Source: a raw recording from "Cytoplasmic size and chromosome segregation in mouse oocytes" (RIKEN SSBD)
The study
The authors artificially halve or double the cytoplasm of mouse oocytes, film controls alongside, and examine the acentrosomal spindle, the chromosomes and the timing of anaphase in meiosis I.

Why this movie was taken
It is one recording of many, made to compare live oocytes with different amounts of cytoplasm; it was not chosen for what it shows and may be uneventful. Whether this oocyte is halved, doubled or a control was not recorded. Left panel: confocal fluorescence, a maximum projection of 11 planes 4 µm apart, so depth is lost. No markers are named: green (EGFP channel) is probably spindle microtubules and magenta (mCherry channel) probably chromosomes, both inferred. Right panel: transmitted light, middle plane only. Each panel is 53 µm wide (0.119 µm per pixel). 200 frames about 5.04 min apart, 0 to 1003 min; the stage at the first frame is not recorded. 19 frames are missing and black. Jumps of the whole field are probably the microscope re-centring on the chromosomes. Images are smoothed, with gamma 0.8 and one fixed contrast per channel, so a weak channel may show mostly background; bleaching is uncorrected.

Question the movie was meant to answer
How do the spindle and chromosomes behave over time during meiosis I, and does this depend on the amount of cytoplasm?

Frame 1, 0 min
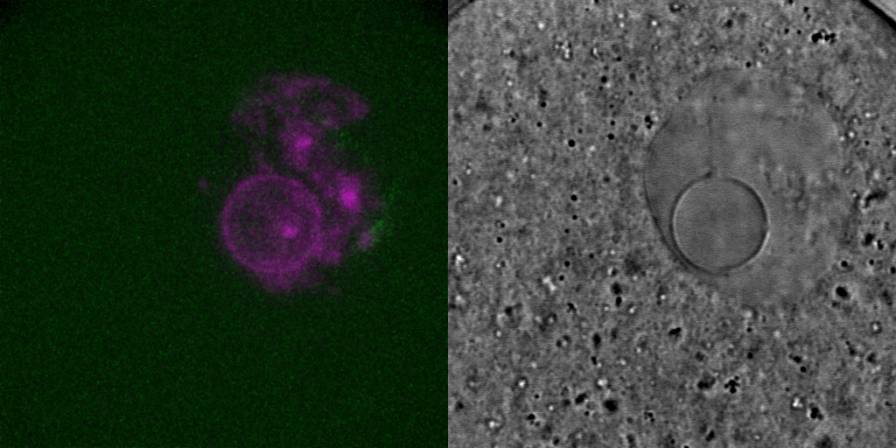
This is a fully grown mouse oocyte still in prophase I arrest, or just leaving it: its large nucleus, the germinal vesicle, is a clear area about 25 µm across within granular cytoplasm. Inside lies one smooth, dense nucleolus about 11 µm wide. The probable chromosome marker rings it and extends in clumps through the nucleoplasm, matching the "surrounded nucleolus" state that, in other work, goes with transcriptional silence and competence to mature.

Normally, rising Cdk1 activity breaks down the nuclear envelope, disperses the nucleolus and condenses chromatin into 20 bivalents. Without centrosomes containing centrioles, microtubules grow around the chromosomes and from many acentriolar organizing centres, then sort into a bipolar spindle. Anaphase separates homologous chromosomes, and one set leaves in a small polar body. The study asks whether cytoplasmic volume alters spindle size, chromosome alignment and the checkpoint's control of anaphase timing.

No spindle exists yet. The probable microtubule signal is diffuse, except for a faint patch beside the nucleus, perhaps a perinuclear organizing centre. The nuclear border is crisp beside the nucleolus but blurred on the opposite side; this could be early breakdown or simply a curved envelope leaving the focal plane. The oocyte exceeds the field, so its volume cannot be judged.

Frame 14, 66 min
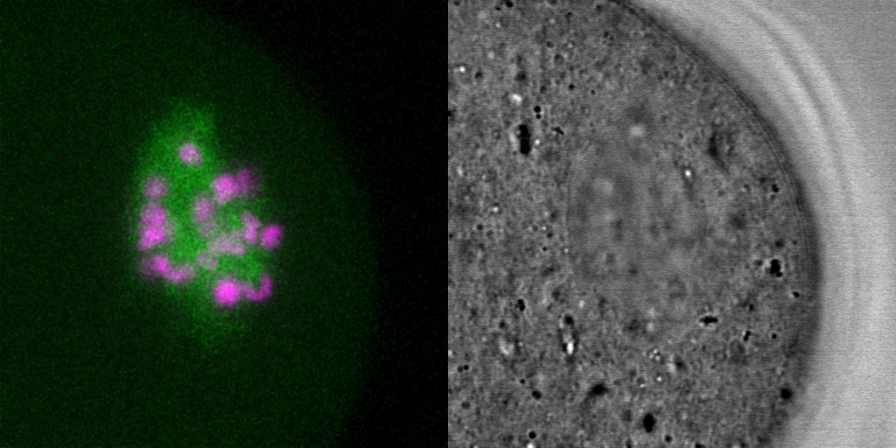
The oocyte has left prophase arrest and entered prometaphase I. Germinal vesicle breakdown fell between 10 and 15 min: at 10 min the nucleolus had already shrunk to about 9 µm, and by 15 min the nuclear border was gone and only a faint remnant of about 4 µm marked the nucleolus. This fits rising Cdk1 activity and suggests that the blurred border at 0 min was early breakdown.

The chromatin first gathered into a compact cluster of looped strands, then condensed, resolving by 45 min into separate rounded bodies, probably bivalents. Overlap in the projection prevents a count of 20.

Microtubule signal stayed a small patch until 30 min, on the side where the first faint patch lay, supporting an organizing centre there. It then spread rapidly among the chromosomes, probably through chromatin-driven (Ran-GTP) nucleation plus organizing-centre activity. By 66 min it is a somewhat elongated mass about 30 µm long, without clear poles, and it coincides with a granule-poor zone. Bivalents are scattered over it and are not yet aligned.

The visible cortex follows a circle about 75 µm across, within the 70-80 µm usual for mouse oocytes (PMC4728387). Halving such a cell would give about 60 µm and doubling about 94 µm, so this oocyte probably has near-normal volume, though its treatment is unrecorded.

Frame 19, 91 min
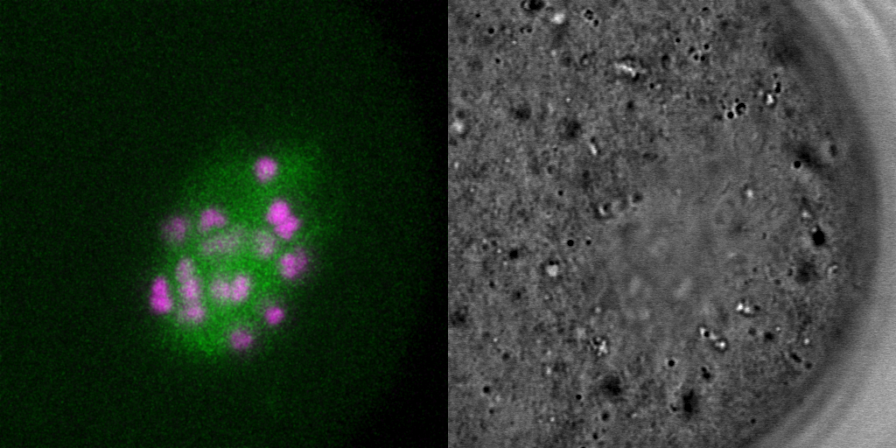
The oocyte stays in prometaphase I, and its microtubule mass is tidying up rather than growing. It remains about 28-30 µm long, but the narrow extension at one end has been absorbed into a smoother, broader oval. Motors and crosslinkers are probably bundling and sorting microtubules, yet the ends are still blunt and no focused poles are visible.

The bivalents have spread apart and now stand out as separate bodies, several lying along the margin of the mass with fainter ones projected across its middle. This would fit bivalents riding on the spindle surface, as seen in other mouse oocyte work before they gather into an equatorial belt, but the projection cannot separate surface from interior. Each moves only a few micrometres between frames. One stays near the same end throughout, so congression is incomplete.

The mass's long axis has tilted gradually; the spindle or the whole oocyte may have turned. The spindle has not clearly moved toward the cortex.

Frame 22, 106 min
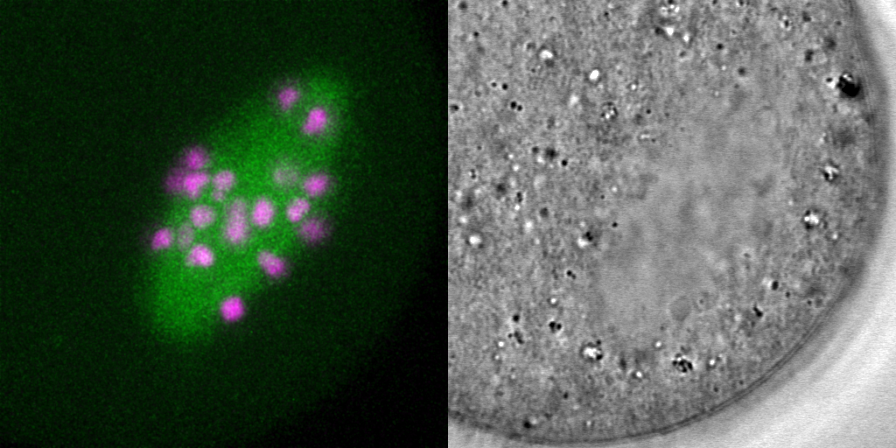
The spindle is now becoming bipolar: its microtubule mass has stretched steadily from about 28 to 38 µm along one axis while its width has changed little, and the granule-poor zone has lengthened with it. The likely cause is motor-driven sorting, with kinesin-5 sliding antiparallel microtubules apart, as in other mouse oocyte work. Some of the gain could be the spindle tilting into the image plane, since the projection hides depth. The ends are tapering but remain broad and diffuse, so pole focusing is unfinished.

The bivalents are being carried apart with the lengthening mass rather than gathering at its equator: their spread along the axis grew from about 21 to 25 µm. One end of the mass became largely free of bivalents, which suggests that microtubules are extending beyond the chromosomes there, while two bivalents persist near the opposite end and one on the flank. Congression is therefore not yet under way, and the oocyte remains in prometaphase I. The spindle lies roughly alongside the nearest cortex, with no clear migration toward it.

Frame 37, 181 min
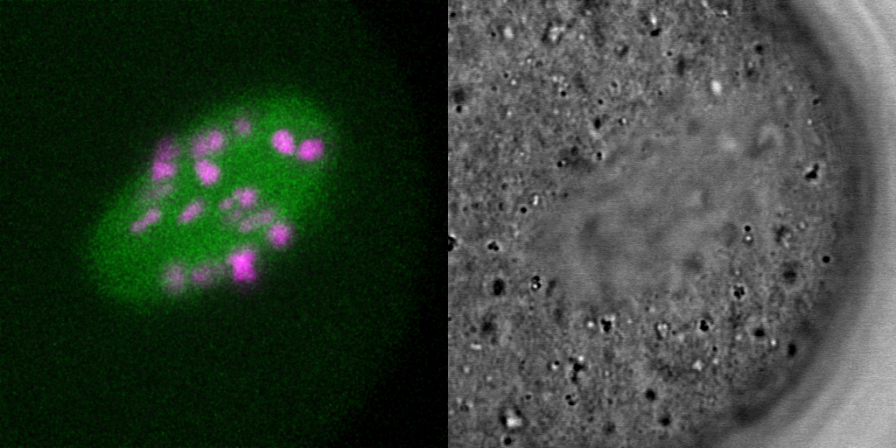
The spindle has stopped lengthening, and the oocyte remains in prometaphase I with its bivalents still unaligned. Its microtubule mass held its greatest length, near 40 µm, from about 116 to 146 min, then eased back to about 36 µm as a blunt-ended barrel. Outward sliding is probably now balanced by inward forces or microtubule loss, though tilt in depth could account for a few micrometres.

The bivalents first spread further along the spindle, to about 29 µm by 146-151 min, then drew back to about 23 µm by 181 min, the first sign of congression. Several have changed from rounded bodies to short rods lying parallel to the spindle axis. This suggests that microtubules are pulling homologs toward opposite ends, although attachments cannot be seen. Neighbours reshuffle throughout, yet bivalents still span much of the spindle: two sit near one end and a string lies along one flank.

The axis has turned about 20°, so one end points more toward the nearby cortex. Whether the spindle or the whole oocyte turned is unclear, and the chromosomes are still about 23-24 µm from the cortex, so there is no migration yet.

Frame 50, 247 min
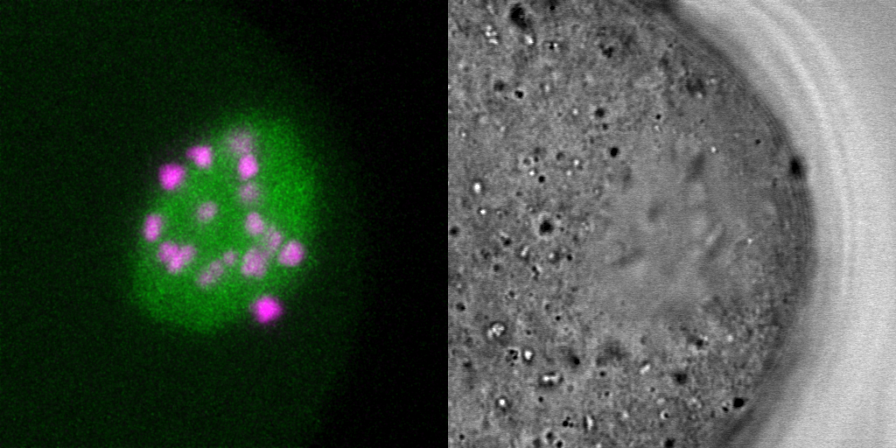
The oocyte remains in prometaphase I, but its bivalents have withdrawn from the spindle ends, a modest step toward congression. The pair near the cortex-facing end moved inward after 192 min, leaving both ends mostly free of chromosomes. The rest occupy a broad middle zone about 17 µm deep, not a tight plate. One bright bivalent stays on the flank throughout and ends up jutting from the microtubule mass, so it may be poorly captured or riding on the surface.

The spindle's apparent length fell gradually from about 36 to 30 µm with little change in width. Microtubule loss or inward motor forces could shorten it, but I favour tilt in depth as part of the cause: many rod-like bivalents now look round, and several outline an open ring, as an obliquely viewed belt would.

The spindle has also come closer to the cortex. Its axis swung back toward parallel with the nearby cortex, the chromosomes' mean distance from it fell steadily from about 23 to 16 µm, and the spindle's edge went from about 9 to 5 µm away. This fits migration, which actin normally drives in mouse oocytes. The distance is taken to the fluorescent outline of the projected stack, so the transmitted-light focus does not explain it, but rolling of the oocyte could mimic part of it.

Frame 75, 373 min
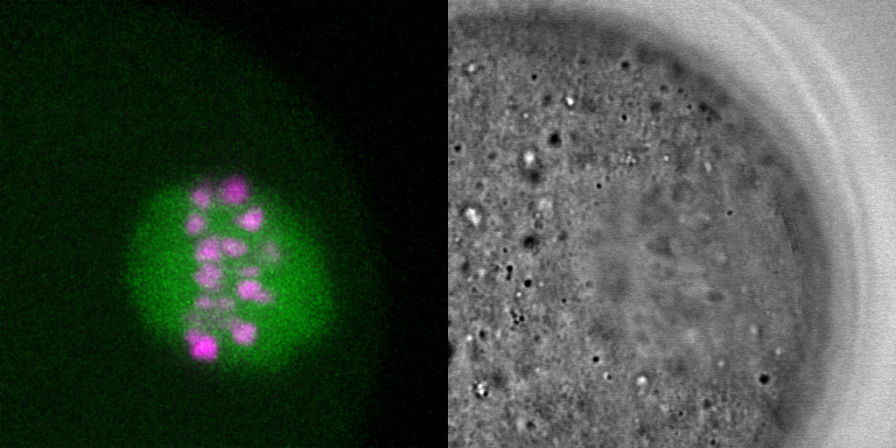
The bivalents have congressed into an equatorial belt, bringing the oocyte to late prometaphase, close to metaphase I. The open ring seen at 247 min closed into a band across the spindle between 272 and 292 min, already about 10 µm thick and 20 µm long. It loosened to about 12-13 µm around 307-312 min, then held near 9-10 µm from 328 min, leaving both ends clear. Balanced pulling on homologs plus chromokinesin pushing probably centres them. The two loose columns at 373 min may be the belt's near and far sides; they show no sustained separation, so this is not anaphase.

The spindle shortened from about 30 to 25 µm, becoming a broad barrel almost as wide as long. Closing of the ring means that the spindle axis has come into the image plane, yet its length still fell, so real shortening has added to any tilt.

The bright flank bivalent has stayed at the belt's edge, which fits surface riding better than failed capture. The spindle axis has turned so that one end faces the cortex. The chromosomes came within about 15 µm of it at 277 min and are now about 18 µm away, so their approach has stopped.

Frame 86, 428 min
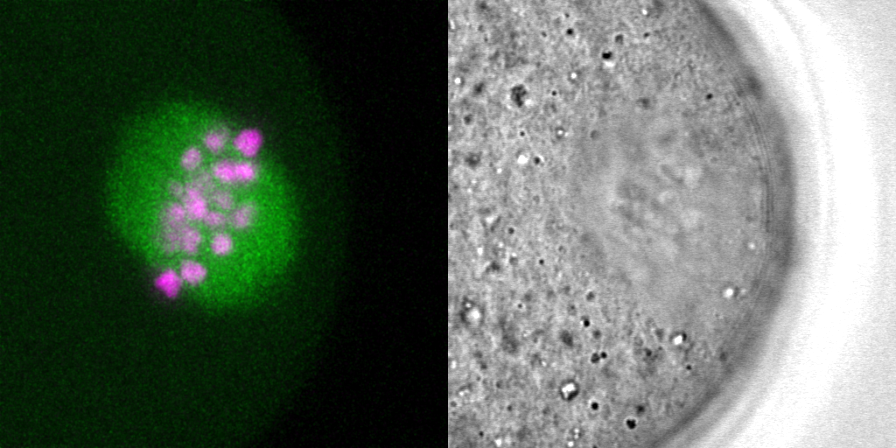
The oocyte is holding in late prometaphase to metaphase I, roughly 410 min after germinal vesicle breakdown, with no homolog separation. Its bivalents keep shuffling within the belt, but the belt stays about 19-20 µm long and is still loose, with some bivalents off the midline toward the cortex-facing side. Several stretch into short rods along the spindle axis, clearest from 383 to 418 min and also visible by transmitted light, which fits homologs under opposing pull. APC/C activity is probably still too low to trigger anaphase, through checkpoint signalling or slow build-up; this movie cannot say which.

The spindle stays a broad barrel about 25 µm long, so the earlier shortening has levelled off. Bright bivalents persist at both belt edges, and one protrudes beyond the microtubule mass, again fitting peripheral riding.

Belt and spindle turned together by about 20°, mostly after 393 min, so they behave as one mechanical unit. The near spindle end remains about 5 µm from the cortex, giving no convincing migration.

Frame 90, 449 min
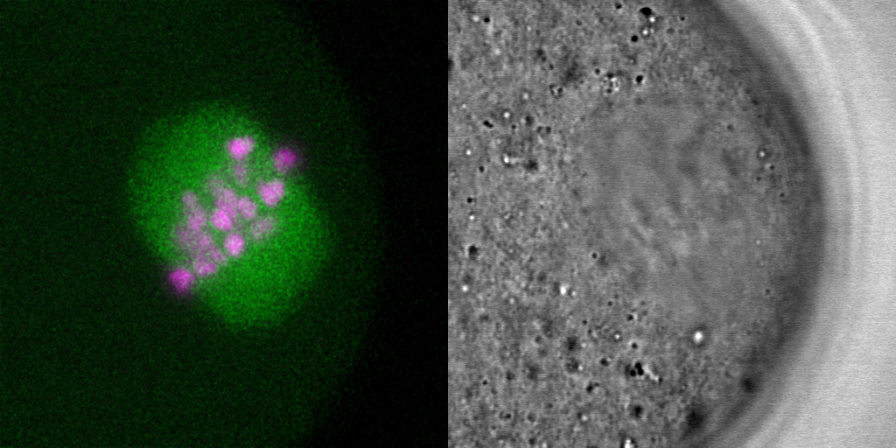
The oocyte is still holding in late prometaphase to metaphase I, about 435 min after germinal vesicle breakdown, and its homologs have not separated. Bivalents keep shuffling, but the belt stays about 19-20 µm long and 9-10 µm wide, with a few still off the midline, so it has not tightened into a flat plate. Short rods and parallel stripes in the transmitted-light view run along the spindle axis, again fitting homologs held under opposing pull.

The belt turned by roughly 15-20°, almost entirely in the last 5 min. The microtubule mass, hard to orient because it is nearly round, turned by about 10° in the same direction, so the spindle probably swung as a whole while the bivalents shifted a little within it. The two edge bivalents persist in notches of the mass, and their dimming comes and goes, probably as they move in depth. The chromosomes remain about 17-18 µm from the facing cortex, so I see no further approach.

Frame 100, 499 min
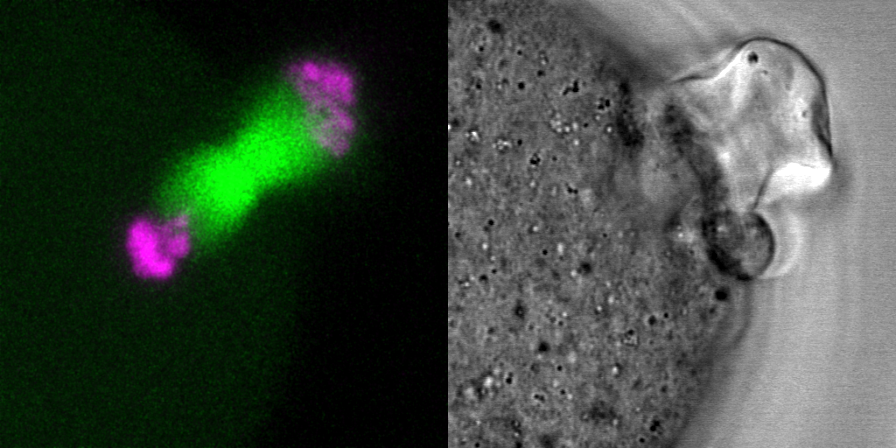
The oocyte has entered anaphase I and is now extruding a polar body. Before it did, its spindle turned parallel to the cortex, with its edge only about 5 µm away and the chromosomes about 15 µm away. At 474 min bivalents still formed a loose belt; at 479 min, about 465 min after germinal vesicle breakdown, two sets already lay about 13 µm apart. Separase, released by APC/C, has probably cut arm cohesin. The sets were 21 µm apart at 484, 23 at 489 and 27 at 499 min, so separation slowed. A few chromosomes trailed both sets at first; one lagged behind the deeper set until 489 min but appears to have rejoined it.

At 484 min the cortex bulged beside each set, with a furrow between, probably through chromatin-induced actomyosin contraction. The spindle then swung about 45-50°, carrying one set into the larger bulge while the other sank inward and its bulge shrank to a small sphere. In anaphase II of activated mouse eggs, furrow contraction and attraction of chromatin to the cortex drive a similar rotation (PMC8448345). Asymmetry here was therefore completed by late rotation.

Microtubules have compacted into a bright, waisted midzone at the protrusion's neck, consistent with central-spindle bundling and ring constriction. The persisting midzone gives no evidence of completed abscission.

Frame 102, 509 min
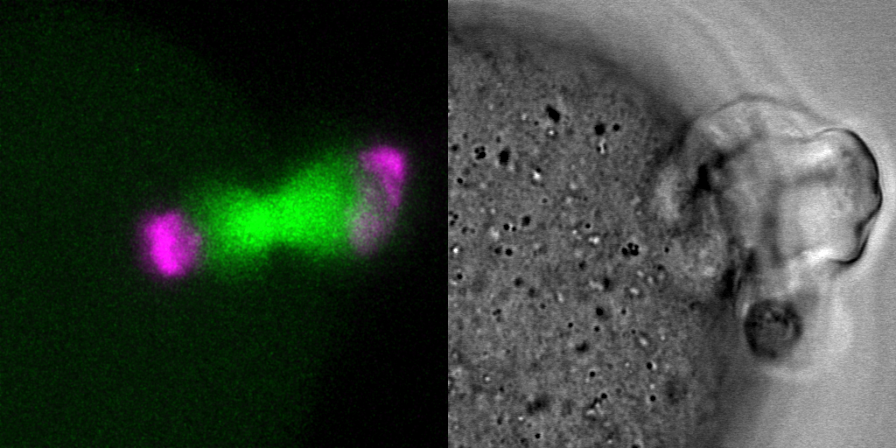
The oocyte is still extruding its polar body, and the division axis now stands almost perpendicular to the cortex, with one chromosome set at the outer end of the protrusion and the other about 13 µm inside. The axis turned by roughly 30°, but the protrusion and the small dark sphere beside it turned the same way by 20-30°, so much of this swing could be the whole oocyte rolling rather than the spindle moving within it. The sphere holds no visible chromosomes. It is what remains of the second bulge, which shrank and rounded up after its chromosome set sank inward.

Chromosome separation has paused at 26-27 µm. The work has shifted to cytokinesis: the microtubule waist has narrowed by a micrometre or two at the neck, to about 6 µm, consistent with an actomyosin ring squeezing the central spindle. The retained set has compacted into one mass, while the outer set is spread in an arc about 12 µm long. Microtubules still cross the neck, so abscission is not evident.

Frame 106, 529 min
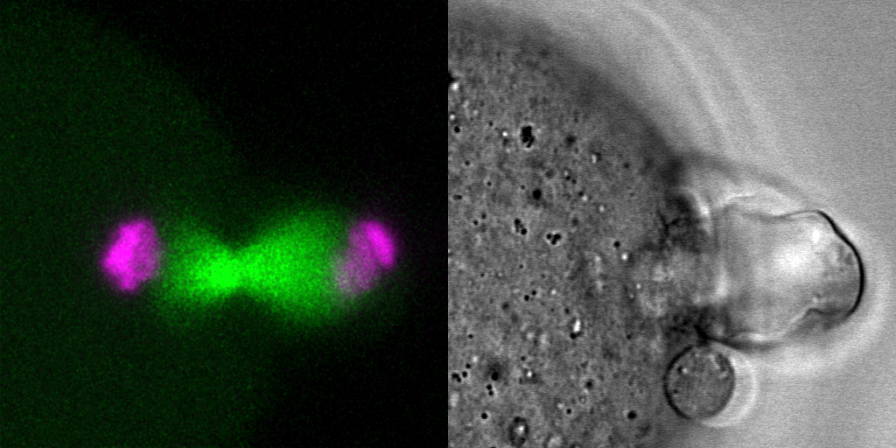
The oocyte is still in cytokinesis, slowly tightening the polar body's neck around the central spindle. The microtubule waist has narrowed a little, from about 6 to 4-5 µm, and its notches have sharpened, as expected from continued actomyosin ring constriction. Microtubules fan broadly into the polar body, while the brightest bundle sits at the neck, slightly toward the oocyte, and persists. Fluorescence remains continuous across the neck, giving no sign of abscission.

The chromosome sets are creeping apart, from about 26 to 28 µm in 20 min. That is roughly a tenth of a micrometre per minute, against one to two in early anaphase, so the central spindle may still be sliding slowly. The outer set's arc has shortened from roughly 12 to 9 µm, probably through clustering, though tilt could contribute.

The polar body has lost its deep lobes and become more conical, perhaps as cortical contraction grows more even. The division axis, protrusion and chromosome-free sphere again turn together, by about 10-15°, favouring whole-oocyte rolling.

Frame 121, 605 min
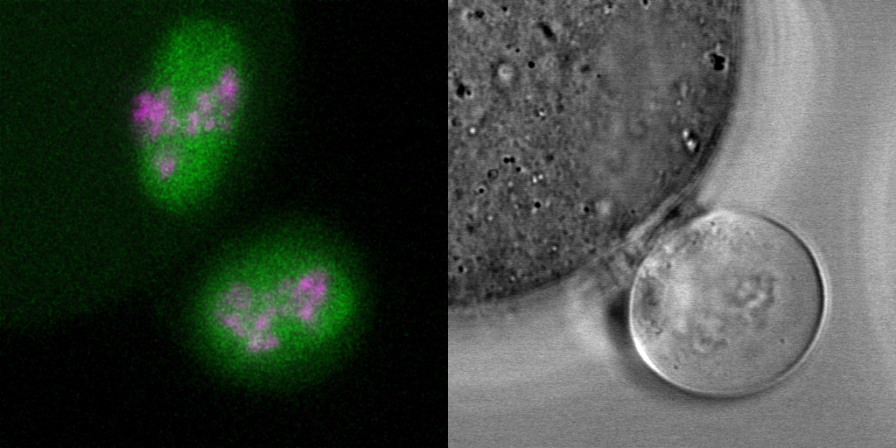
The oocyte has passed from meiosis I straight into meiosis II, building a second spindle without forming a nucleus. The sets kept creeping apart, from 28 to about 32 µm by 570 min, so late anaphase elongation went on through cytokinesis. The waist narrowed to about 3 µm at 554 min; by 570 min the bright midzone was gone, leaving a thread about 2 µm wide. The retained chromosomes, probably sister-chromatid pairs, spread out amid new microtubules by 580 min, fitting Cdk1 reactivation after its fall at anaphase and chromatin-driven assembly.

By 590 min these microtubules formed an elongated spindle about 23 µm long, far faster than in meiosis I. It lies alongside the cortex, with most chromosomes in a loose belt; one remains toward an end, so alignment is incomplete.

The polar body has rounded to about 23 µm, probably as cortical contraction relaxed. Its chromosomes have also unpacked, within a dense oval of microtubule signal about 18 by 13 µm that is brighter than the surrounding cytoplasm. It looks like a spindle-like array without clear poles. The bridge signal has disappeared, consistent with completed cytokinesis, though a thin connection could remain.

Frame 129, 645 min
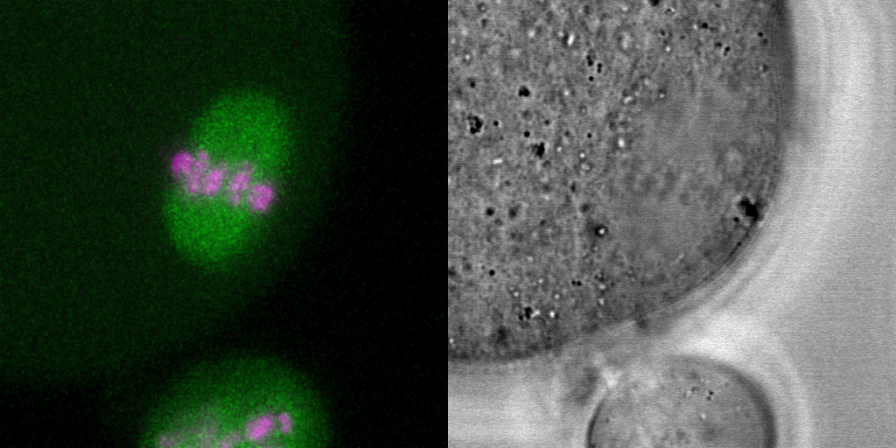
The oocyte has brought its second spindle to metaphase II, with its chromosomes, probably sister-chromatid pairs, lined up on the equator. The straggler near one end was still apart at 610 min, and a faint chromosome lay off the belt again at 625 min. By 630 min the belt was about 8 µm wide, and by 640-645 min it was a plate about 5 µm thick and 12 µm long, flatter than the 9-10 µm belt of meiosis I. Balanced pulling on sister kinetochores probably centres them.

The spindle stays a blunt barrel about 21-22 µm long, lying parallel to the cortex, so alignment occurred without obvious spindle remodelling. In other mouse oocytes, Emi2 restrains APC/C at this stage until fertilization; a lasting plate would support that here.

The polar body's chromosomes remain in two groups strung along its oval microtubule mass, which has stretched slightly to about 20 by 13 µm. One group straightened from 625 min into two short parallel bars, while the other stayed scattered. Microtubule forces may be organizing them, but the mass has no clear poles or equatorial plate, and the groups show no sustained separation.

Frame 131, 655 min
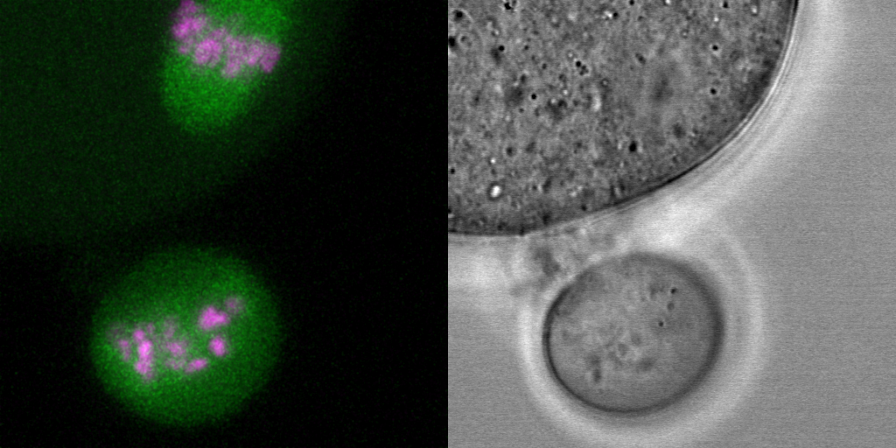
The oocyte is holding at metaphase II with no sister separation, though 10 minutes is too short to show a lasting arrest. Its plate is a little rougher: chromosomes at the end farther from the cortex scattered toward one pole by 650 min, and the belt is now about 6-7 µm thick and still roughly 12 µm long. This fits chromosomes oscillating at the equator, or a slight tilt. Spindle length cannot be judged, because one end has left the field.

The polar body, now fully visible, has not organized its chromosomes. They form two loose groups joined by scattered bodies across about 14-16 µm, and its oval microtubule mass has begun to lose its shape: the bright zone widened from about 13 to 15 µm and its margin blurred into the rest of the cell. This suggests that microtubules are depolymerizing and freeing tubulin. The bars at 645 min were therefore not the start of a plate.

The polar body also slid about 5 µm sideways relative to the oocyte's spindle, mostly after 650 min. The debris between the two cells moved similarly, so rolling of the oocyte may explain it; this does not by itself prove abscission.

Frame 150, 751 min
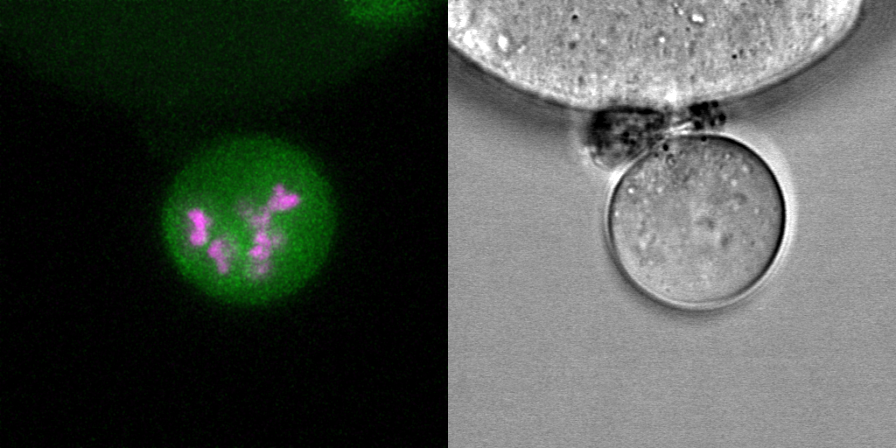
The oocyte keeps its sister chromatids together at metaphase II through at least 731 min, the last view of its chromosomes. The belt loosened to roughly 7-8 µm thick by 660-670 min, looked widest around 690 min with one body set off toward a pole, and was still about 8 µm thick when fully in view at 726 min. It never formed two sets. That fits movement around the equator or changing tilt rather than anaphase. By 736 min essentially only a spindle end remains in view, probably because the microscope has followed the polar body's chromosomes, so a lasting arrest can no longer be tested here.

The polar body's microtubule mass finished dispersing by about 665-685 min, leaving diffuse signal and no bipolar spindle. Its chromosomes have gathered into two columns. The scattered middle bodies mostly joined one column by 736 min, leaving a gap, yet the columns stay about 7-8 µm apart, so clustering opened the gap rather than poleward separation. The chromosomes remain compact, with no nucleus visible, suggesting persistent Cdk1 activity. A complete cell outline now faces the oocyte across debris, supporting separation, though a thin bridge could be hidden there.

